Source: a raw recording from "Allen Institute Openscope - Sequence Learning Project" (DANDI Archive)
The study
Head-fixed mice on a running wheel passively watch three 2 s greyscale natural movie clips (A, B, C) while two-photon microscopy images four visual cortical areas at two depths each. Random-order sessions come before and after training sessions with the fixed order A-B-C. The study asks whether cortical neurons come to predict a learned sequence, and whether this is common to several areas.

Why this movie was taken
It is one excerpt of many, not chosen for what it shows, from a training session (repeats 407-417 of 500, 41 min in; 2 earlier training sessions on record). Awake female mouse 686385, 164 days old, Cux2-CreERT2;Camk2a-tTA;Ai93(TITL-GCaMP6f); posteromedial visual cortex (PM), 275 µm deep. GCaMP6f in upper-layer excitatory neurons brightens when a cell fires. Left: fluorescence, fixed contrast. Right: dF/F against each pixel's median in this clip, 0% (black) to +68% (white), with more smoothing; flickering speckle is noise. 142 frames, 0 to 59.26 s, about 0.42 s apart, each averaging 4 raw frames; 1.2 µm per pixel. Motion-corrected by the authors. Clips run back to back: A starts at 2.7, 8.8, 14.8 s and about every 6 s until 56.8 s; B and C follow at 2 s steps. Mean running speed is 0 except 3, 3 and 1 cm/s in the 3 s bins from 45 to 54 s.

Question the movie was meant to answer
Which cells in this field change in fluorescence, when, and is there any relation to the clips or to running?

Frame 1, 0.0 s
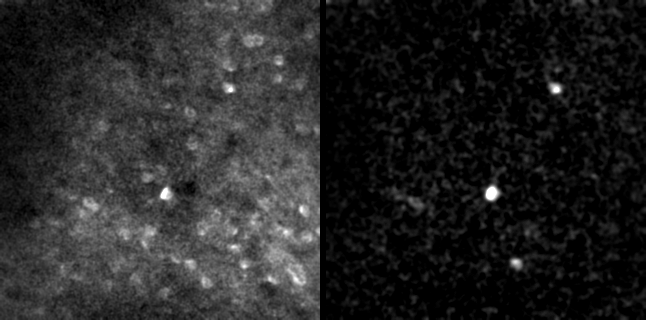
Excitatory pyramidal neurons of layer 2/3 in PM, a higher visual area, are being read out through GCaMP6f. Each burst of spikes lets calcium in through voltage-gated channels, and the indicator brightens within a few hundred milliseconds, then fades over roughly a second or less after modest firing. Each frame therefore sums recent spiking rather than resolving single spikes. PM receives input from V1 and other cortical and thalamic sources, and upper-layer cells typically fire sparsely, so most should be quiet at any moment. The experiment asks whether, with A-B-C now well practised, some cells fire at a fixed point in the sequence, or even ahead of a clip, or instead follow running or internal state.

The animal is still and clip B is playing, about 0.7 s before C. Dozens of somata are faintly visible, several as rings because the indicator is largely kept out of the nucleus, but only three stand clearly above their own median: a very bright cell beside a dark gap, probably a blood vessel, a second nearer the upper edge, and a weaker third below. Their calcium rose before or at the start of the recording, so its onset is unseen. One frame cannot tie them to B; recurrence every 6 s would be the test.

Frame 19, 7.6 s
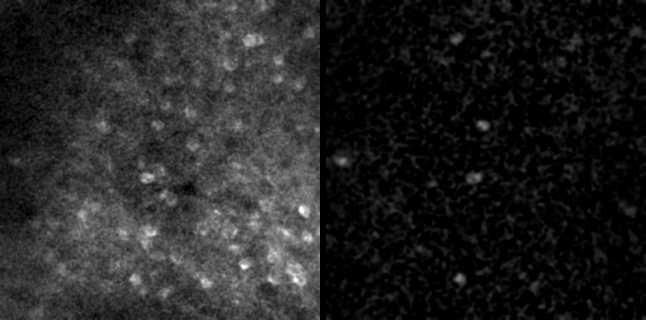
Sparse firing passes between different small groups of layer 2/3 cells while the mouse stays still, so running cannot explain the turnover. The very bright cell beside the dark gap falls to a weak signal by 1.3 s and to baseline by 2.5 s, as expected when firing stops and calcium is pumped out. It and the other two initial cells are quiet at 5.9-6.3 s, the same part of clip B one cycle later, so their first activity is at best unreliable; another cell below the gap rises modestly then, 1.2 s into B.

The strongest new firing comes 1.0-1.4 s into C: an upper-right cell becomes very bright, and a lower-right neuron lights up with processes by 2.1 s, which suggests a strong burst reaching its dendrites. The lower-right neuron stays raised into A, but the field is nearly silent at 3.8 s.

A cell near the lower edge is the best sequence candidate. It peaks 0.6 s into C at 1.3 s, late in B at 6.3 s and again 0.4 s into C at 7.1 s. An upper-middle cell is raised in C at 2.5 and 7.6 s, but also late in A at 4.6 s. Two cycles could match by chance, and activity starting before C may be a response to B rather than prediction.

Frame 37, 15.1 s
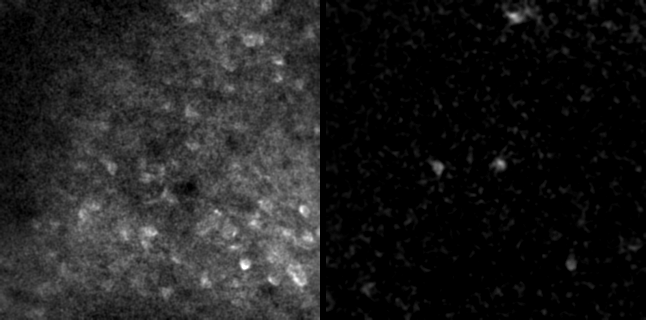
The layer 2/3 cells keep turning over while the mouse stays still, and the third cycle only partly supports the earlier candidates. The lower-edge cell is weakly raised 0.6 s into C at 13.4 s, the phase it had at 1.3 and 7.1 s, while the upper-middle cell stays quiet. The gap-side cell is silent throughout; a different cell about 30 µm up and left of it is raised in C at 7.6-8.0 s and in B at 11.3-11.8 s.

The strongest transients each last about two frames: a lower-right cell across the A-B switch at 10.5-10.9 s, an upper-left cell 1.4 s into B at 12.2 s, and another lower-right cell late in C at 14.3 s. The first of these returns late in B and again at 14.3-14.7 s, so much of its signal in A now is carry-over. A cell left of the gap is raised at 9.2 s, in B at 12.6 s and again now; 9.2 s and now are both about 0.4 s into A.

Another cell above the gap is raised in A at 10.1 s and now, and a cell at the top edge 1 s into A at 9.7 s. Two matches are still weak evidence for a preference.

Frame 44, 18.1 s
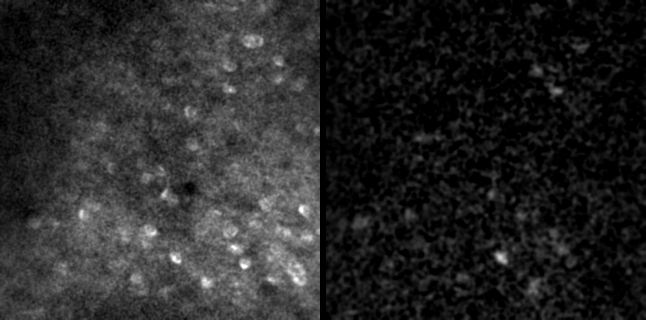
The layer 2/3 activity hands over from the A group to new cells during B, with the mouse still stationary. The left cell of the earlier pair is back near baseline by 15.6 s, while the cell above the gap stays raised through A until about 16.4 s. The top-edge cell fires 0.8 s into A at 15.6 s, repeating its timing of the last cycle, so an A response is plausible for both. Two neighbouring cells near the lower edge rise at B onset at 16.8 s; the lower of the two also rose at the B onset at 4.6 s. By 17.2 s somatic signals are nearly absent.

At 17.7 s the cell beside the gap and one in the upper right brighten sharply, then largely fade by 18.1 s as a third, below the gap, rises. Such brief transients suggest short bursts, probably of few spikes. The first two were also the two brightest cells at 0.0 s, in the same part of B, and neither has fired clearly in A or C, so shared B drive is possible although they skipped two B clips. The below-gap cell is at 1.3 s into B, close to its 1.2 s at 5.9 s. A slight diffuse rise could be neuropil input or focus drift.

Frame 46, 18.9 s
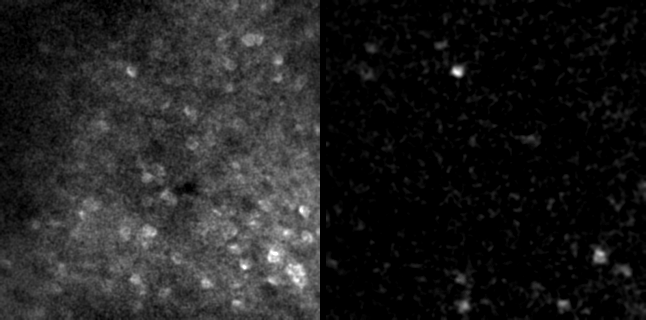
Different layer 2/3 cells fire as B gives way to C, again with the mouse still, so the rapid turnover continues. The cell below the gap is near baseline by 18.5 s, when an upper-left cell and one at the lower right edge brighten sharply. The upper-left cell, which also fired 1.4 s into B at 12.2 s, is still strong at 18.9 s, consistent with a burst followed by indicator decay, whereas the edge cell has roughly halved.

Both rose before C began at 18.8 s, so C's onset is unlikely to have triggered them; a response to late B, anticipation of C and spontaneous firing all remain possible. With two late-B bursts, the upper-left cell is now a candidate, and a return near 24.5 s would be the test.

Another lower-right cell and a weaker neighbour are raised by 18.9 s, with faint lower-edge cells. The first was also raised just after the C onset at 13.0 s, so a fast C response is possible, given that each frame pools about 0.4 s of firing. The diffuse signal falls again; lower neuropil input is possible, but a small focus shift may contribute.

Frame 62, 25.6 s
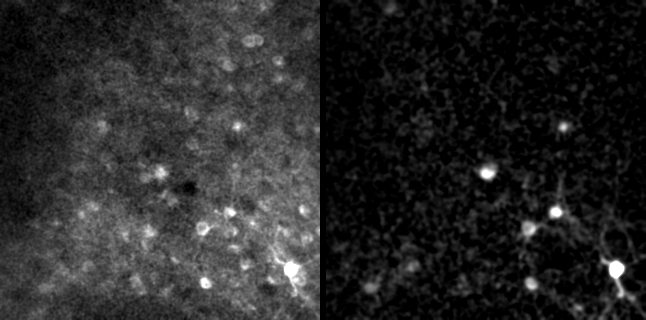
Firing stays sparse through A and most of B, then several layer 2/3 cells become strongly active together 0.8 s into C, with the mouse still motionless. Early in the previous C the lower-edge candidate fires at 19.3 s, 0.5 s in, and a lower-right cell follows at 20.2 s and is back near baseline by 21.0 s. In B the below-gap cell returns at 24.0 s, 1.2 s in, as at 5.9 and 18.1 s, so its B preference is becoming credible. The upper-left cell fails its test, staying dark at 24.4 s.

By 25.6 s one lower-right neuron far outshines the rest, and its proximal dendrites are visible too. This suggests a strong spike burst, with backpropagating action potentials probably opening dendritic calcium channels. It is the neuron that lit up with processes 1.0-1.4 s into C at 1.7-2.1 s. Cells left of and to the lower right of the gap, and one to its upper right, are raised as well.

C could be driving this group through shared input, but it was not evident in the three C clips between, so spontaneous co-activation remains possible. The lower-edge candidate fires late in B at 24.4 s and again 0.4 s into C, which makes at least four C clips in which it rose within 0.6 s of onset.

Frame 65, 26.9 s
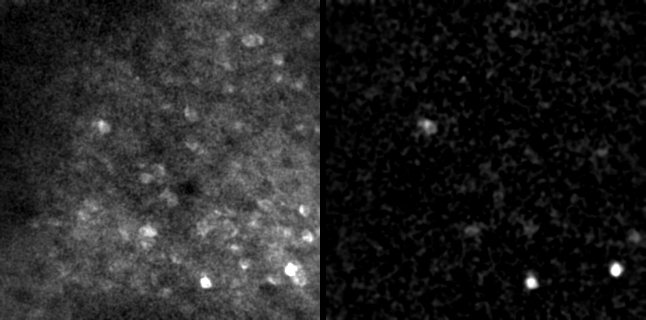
The C group breaks up cell by cell rather than shutting off together, leaving two neurons clearly active as A begins, with the mouse still motionless. The lower-right neuron loses most of its dendritic signal by 26.1 s while its soma stays very bright, then shrinks slightly by 26.9 s. Thin dendrites usually clear calcium faster than the soma, so this fits a burst ending, though a slight focus change could also hide them. The cell left of the gap, joined by a neighbour at 26.1 s, fades by 26.5 s, and the one to the gap's lower right is gone by then too.

An upper-left cell brightens at 26.1 s, 1.3 s into C, and fades slowly. The other survivor is a lower-edge cell below and right of the gap, which dips after 25.6 s, then becomes strong at 26.5 s, before A starts, so its signal in A is carry-over. That probably reflects renewed firing, but another cell below the gap also dips and returns, so focus may contribute. It is not the lower-edge candidate, which lies about 85 µm away and is already near baseline, as in the earlier C clips where it fired only near onset.

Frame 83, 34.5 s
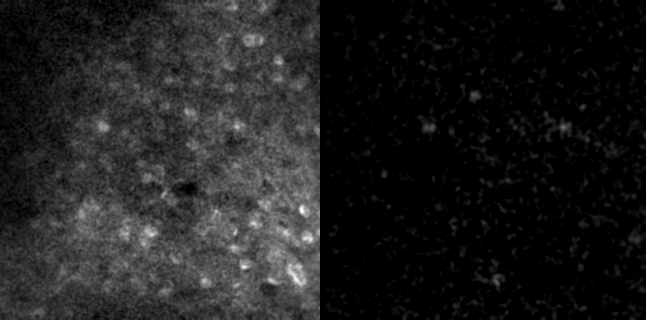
The layer 2/3 cells fall almost silent during A and early B, then fire in turn through B and the next C, with the mouse still motionless. The two neurons that outlasted the last C are at baseline by 28.2 s, when a right-edge cell is active. The below-gap cell is strong 1.0 s into B at 29.8 s, fading over about 1 s, so it has now fired near this point in three successive B clips; a B response is the simplest reading.

By 30.7 s, just before C, the lower-right cell seen at 20.2 s is very bright, and it has faded by 31.9 s. Having fired in all three clips, it shows no preference. The lower-edge candidate rises again 0.3-0.7 s into C, at 31.1-31.5 s, which supports its C link.

The upper-left cell starts rising in B at 29.8 s, is strong 1.1 s into C, and fades through A to a faint trace now, so much of its signal in A is probably slow decay. It was also active in the previous C, and the cells left of the gap return weakly with it, but the brightest neuron of that earlier group does not. At 33.6 s the top-edge cell fires 0.9 s into A, for at least the third time at that phase.

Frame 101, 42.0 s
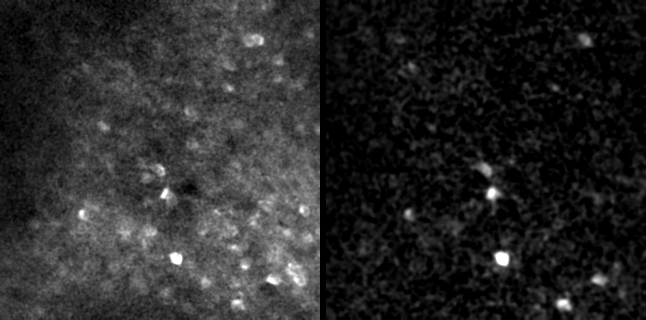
The layer 2/3 cells now give strong evidence for a link to clip B, with the mouse still motionless. The cell below the gap peaks 0.9 s into B at 35.7 s, is dark by the start of C at 37.0 s, and is as bright again 1.2 s into the next B. It has now fired about 1 s into five successive B clips, as well as at 5.9 s, and at no other point, which chance firing would hardly produce.

The gap-side and upper-right cells brighten together 0.9 s into B at 41.6 s, just before the below-gap cell, so the order of 17.7-18.1 s repeats. This is their third strong joint activation, each in B, yet the upper-right cell missed the previous B and the gap-side cell was only weakly raised at its end. Shared drive from a B feature would explain this, with a gain that varies from cycle to cycle. More cells join at the left and lower right, so spontaneous co-activation or arousal may add to it.

The two neighbouring lower-edge cells keep their timing: the lower one rises at both B onsets, and the upper one, the C candidate, 0.6 s into C at 37.4 s. The upper-left cell brightens anew in B at 35.3-35.7 s, then fades through C, weakening its C preference.

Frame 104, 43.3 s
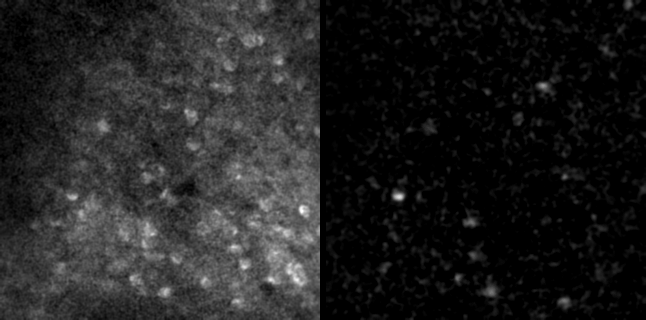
The B-linked co-activation collapses before B ends, and a sparser set of layer 2/3 cells takes over around the switch to C at 42.8 s, with the mouse still motionless. The cell below the gap has lost more than half its signal by 42.4 s, again ending within B as at 35.7-37.0 s. That strengthens its B preference. The gap-side cell fades over about 1 s, consistent with firing ending and indicator decaying. A neighbour to the left of the below-gap cell bursts late in B and dims through early C.

A lower-edge cell below the gap, newly active and about 40 µm from the C candidate, rises at 42.9 s, around the boundary. Each frame pools about 0.4 s, so anticipation and a B or C response cannot be separated. The C candidate itself is only weakly raised 0.5 s into C. A far-left cell brightens at the same time, as it did 0.6 s into C at 1.3 s. An upper-left cell stays only weakly raised.

Some somata and the gap change shape together, so a small focus shift may exaggerate the drops, especially the very fast loss in the below-gap cell.

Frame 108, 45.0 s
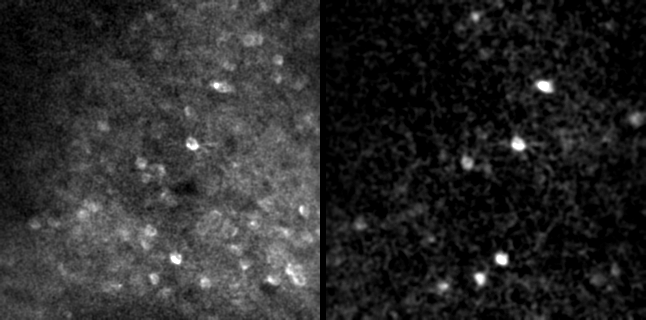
Layer 2/3 firing broadens through C, from brief transients to a larger and more persistent group, as the mouse approaches its first running period. About seven to ten cells per frame are now clearly raised, against two or three for most of the stationary time. The lower-right neuron with dendrites bursts 0.9 s into C, with a process faintly visible at 43.7 s, then weakens over about 0.9 s; it also fired 0.8-1.4 s into C at 2.1 and 25.6 s. Two neighbouring upper cells peak with it and fade similarly. An upper-middle cell, not the one active in the first cycles, climbs from weak at 43.3 s to very bright now, suggesting continued firing.

Along the lower edge, one cell is bright at 44.1-44.6 s and fades as two others take over. The first of these, from 44.6 s, is the below-gap cell, firing as strongly 1.8 s into C as it does in B, so its B preference is not absolute. A cell above the gap is newly bright now, 0.2 s into A, with thin processes; it lies about 30 µm from the one raised in A at 10.1 and 15.1 s.

Mean speed rises only in the 45-48 s bin, so running cannot have started these rises; pre-running arousal might contribute. Slight shape changes allow a small focus shift.

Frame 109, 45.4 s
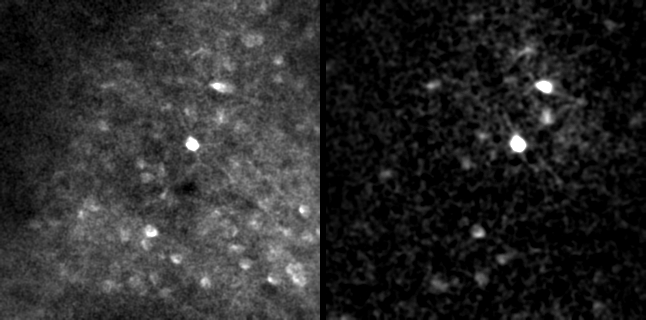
The layer 2/3 activity is dominated by two strongly active neurons 0.6 s into A, within the first time bin with running, while about ten cells in all remain clearly raised. The cell above the gap brightens further, its dark nuclear centre no longer visible and its processes clearer, which suggests continued firing with calcium entering the proximal dendrites. The upper-middle cell stays very bright, so the activity it built up in C carries into A. A cell between and to the right of them rises moderately, as does one below and left of the gap.

The below-gap cell, its lower-edge neighbour and the cell left of the gap drop within one frame. Decay after firing stops could contribute, but different processes come into view at the same moment, including one near the top, so a focal shift, perhaps from body movement, probably exaggerates both gains and losses.

The rise above the gap fits A, but this cell was quiet in every earlier A, so running or arousal could equally drive it; a repeat near 51.4 s would help only if the mouse were still.

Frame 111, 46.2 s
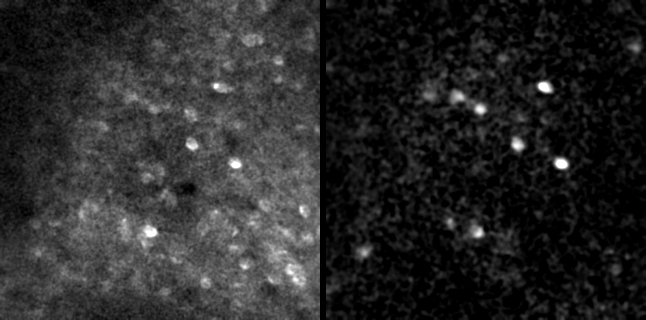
Layer 2/3 firing passes from the above-gap neuron to other cells as A runs on, now 1.4 s in, during the time bin with running. A neuron up and to the right of the gap goes from undetectable to very bright within one frame at 45.8 s and stays bright, so it probably fired a strong burst about 1 s into A. The cell below and left of the gap peaks with it, then dims.

The above-gap neuron loses its processes first and its soma fades by 46.2 s, as expected when a burst ends and thin dendrites clear calcium faster. The upper-middle cell remains bright almost 3 s after its rise in C, suggesting sustained firing rather than slow decay.

Two upper-left cells and a far lower-left one appear at 46.2 s, just as processes elsewhere vanish, so focus may contribute. The mixed rises and falls argue against a uniform running-related gain, but running, arousal and A cannot be separated here.

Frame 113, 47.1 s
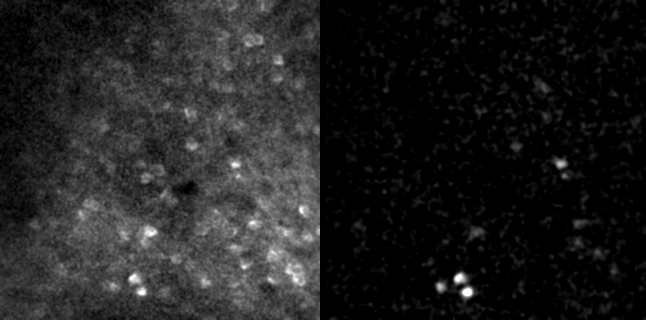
Layer 2/3 activity passes from the A group to a tight cluster of cells near the lower edge as A gives way to B, still in the time bin with running. The lower cell of the neighbouring pair is bright at 46.7 s and brighter at 47.1 s. It has risen at about the onset of every B so far, weakly at 10.9 s and usually by 15-30%, so this is a reliable lock to the A-B switch, now two to three times stronger. Each frame pools about 0.4 s, and B starts at 46.8 s, so the movie cannot say whether the rise begins just before or just after onset: a fast B response, late-A drive and anticipation all fit. Its upper neighbour, which fires mainly early in C, is very bright by 47.1 s and a third cell moderately so. Arousal or running may be raising the gain of this group, which is a guess.

The upper-middle neuron finally loses its long-held signal, and the one up and right of the gap fades more gradually, consistent with firing ending and indicator decay. The upper-left and far lower-left cells are gone within a second. Diffuse signal falls too, so weaker neuropil input or a focus shift may exaggerate these losses. Running does not sustain the A group.

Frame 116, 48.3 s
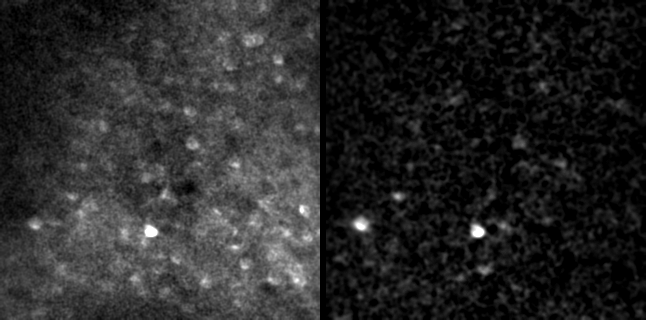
Layer 2/3 firing moves off the lower-edge cluster as B continues, now 1.5 s in and still within the running bins. All three cluster cells fade together over about 0.8 s, as expected when brief bursts end and calcium is cleared. A lower-right neuron bursts at 47.5 s and a left one at 47.9 s. Each weakens sharply within one frame, which suggests few spikes, though movement may shift focus.

By 48.3 s the cell below and left of the gap is very bright, with a far-left cell. The former is neither the below-gap B cell nor its left neighbour but a third cell, which fired about 1 s into A at 45.8 s, so it adds no support to the B link. The below-gap cell is silent at its usual phase, after firing in the previous five B clips, and the gap-side and upper-right cells stay dark too. The B response can therefore fail altogether, here while the mouse is running.

The diffuse signal rises slightly across the field, perhaps from neuropil input linked to running or arousal, but brain movement could also cause it. Five to eight cells remain clearly raised per frame, above the earlier stationary level but no higher than just before running began.

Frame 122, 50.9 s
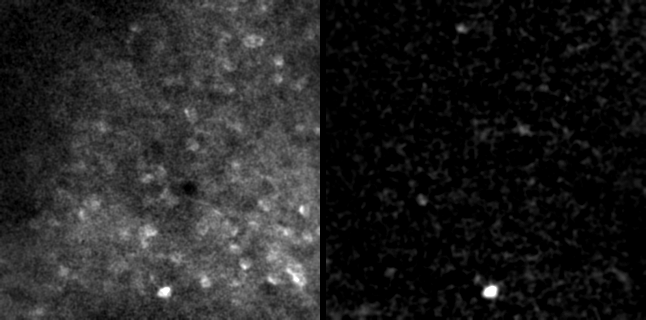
The layer 2/3 activity narrows through C to one dominant lower-edge neuron, with the mouse still in a running bin. The cell below and left of the gap and the far-left cell, bright late in B, lose most of their signal by 49.2 s.

The lower-edge neuron is already bright at 48.8 s, right at C onset. It peaks at 49.2 s, falls by more than half by 50.0 s, then is very bright at 50.4 s and now. Renewed firing late in C fits best, since decay cannot reverse, though movement of the focus could deepen the dip. It is the cell that first rose at the C onset at 42.9 s, not the earlier late-B/C candidate about 40 µm away, so two successive C onsets now match after six without it. A frame pools about 0.4 s, so an onset response is not excluded. Its signal 0.1 s into A is carry-over. The candidate itself rises more modestly 0.4 s into C at 49.2 s, keeping its usual phase.

The upper-middle cell returns in early C, and cells at the top, upper left and lower left fire only briefly. The diffuse signal peaks at 48.8 s, and the number of active cells falls while running continues, so running does not hold this population at a raised level.

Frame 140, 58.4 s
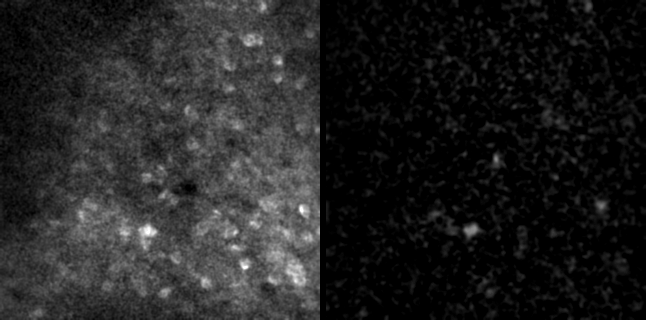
The layer 2/3 population returns to sparse, shifting activity as running slows to about 1 cm/s and stops by 54 s, while the clip-timed cells keep their phases at reduced strength or with extra events. Several scattered cells are active 1.3 s into A at 52.1 s, led by two lower-right neurons, one with a process, but most have faded by 53.4 s. One of these two is very bright to 53.0 s and again in C at 55.5 s, which suggests renewed firing.

The neighbouring lower-edge pair fires at the B onset, at 53.0 s, the lower cell strongly, as at each earlier B. The below-gap cell is weakly raised 1.0-1.4 s into B, while the gap-side and upper-right cells stay dark. A neuron up and left of the gap is very bright through the second half of B, then dims in C. The dominant lower-edge neuron fires 0.3 s into C at 55.1 s, its third C onset in a row, but again in A at 57.6 s.

The cell below and left of the gap brightens 0.4 s before B at 58.4 s; having also fired in A at 45.8 s, it has no fixed phase. Overall, the clips set when a subset of cells tends to fire, while the strength varies greatly from cycle to cycle.

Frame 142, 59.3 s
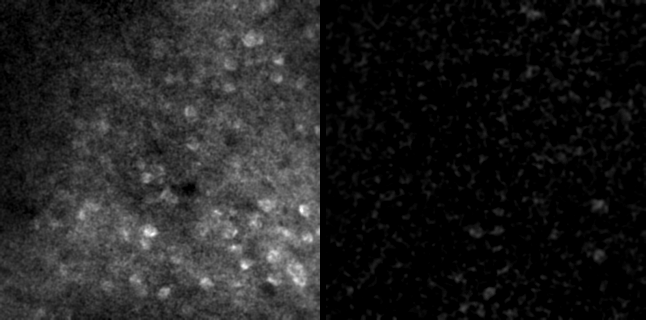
The layer 2/3 cells hand over briefly at the A-B switch and then fall nearly silent 0.5 s into B, with the mouse still. The cell below and left of the gap loses most of its signal by 58.8 s and keeps only a trace now, so its late-A burst was not sustained by B. A lower-right neuron, a weaker one below it, and cells at the lower edge and top brighten at 58.8 s, coinciding with B onset. Among them is the lower cell of the lower-edge pair, which has now risen at each of ten B onsets, here by about 25%. Since a frame pools about 0.4 s, a fast B response and anticipation cannot be told apart.

Most of these signals nearly vanish within one frame, which suggests few spikes, though a small focus shift may deepen the drop. Only faint somata remain, two toward the right edge.

The below-gap, gap-side and upper-right cells are dark, but they usually fire 0.9-1.4 s into B, so the recording ends before a fair test. Ten cycles are enough to show that some cells keep clip time, but a fixed order alone cannot separate prediction from visual drive.

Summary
Layer 2/3 excitatory neurons in PM fire sparsely, and GCaMP6f reports each burst as a rise in somatic calcium that fades over about a second. Small groups of cells replace one another, with near-silent moments at 3.8, 17.2, 28.6 and 59.3 s. Most cells brighten for one to three frames, suggesting short bursts.

Beneath this turnover, a subset of cells keeps clip time with very variable strength. Larger co-activations appear in C at 25.6 s, when a lower-right neuron also shows its proximal dendrites, and in B at 41.6-42.0 s. From 42 s, before the first running bin, clearly active cells rise from about 3 to 7 per frame; they stay raised while the mouse runs slowly and fall back afterwards.

This fits sparse, episodic responses to movie content, as in V1 (PMC8397750), with a gain that probably follows internal state. A small focus shift may exaggerate changes near 45-46 s.

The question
Yes for the clips. A below-gap cell fires about 1 s into B in seven of nine complete B clips (5.9, 18.1, 24.0, 29.8, 35.7, 42.0, weakly 54.2 s) and once late in C (44.6 s). A lower-edge cell rises at all ten B onsets; its upper neighbour rises early in most C clips. Gap-side and upper-right cells fire jointly only in B (0.0, 17.7, 41.6 s), and a top-edge cell about 1 s into A in four cycles. About a third of 184 active spots repeat at the 6 s period more than shifted cycles do; clearly different periods give only a few.

In a recording of the same field three days earlier, with random order, the below-gap cell still responds to B alone, the lower-edge C cell most to C, and the top-edge cell to A. Visual drive therefore explains these preferences without a learned order; prediction is not shown.

For running, the link is unclear: the rise starts before it and declines during it. In other work, running lowers average PM activity (PMC8967903).

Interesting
1. The lower cell of the lower-edge pair marks every A-B switch, most strongly at 46.7-47.1 and 53.0 s. It could signal B's first image, the end of A or a transition. I am confident of the timing lock, not its cause. Faster frames and omitted or swapped clips would test it.

2. Activity rises 2-3 s before the first running bin, including an upper-middle cell bright from late C into A. Pre-running arousal could explain this. I am moderately confident of the rise, less of the cause with one bout. Pupil recording over many bouts would test it.

3. One lower-right neuron fires about 1 s into C at 2.1, 25.6 and 43.7 s, with processes visible each time that lose signal first. This could mark bursts with backpropagating spikes and faster dendritic clearance. I have low to moderate confidence because focus shifts mimic it. Fast volumetric imaging with a calcium-independent red label would separate these.

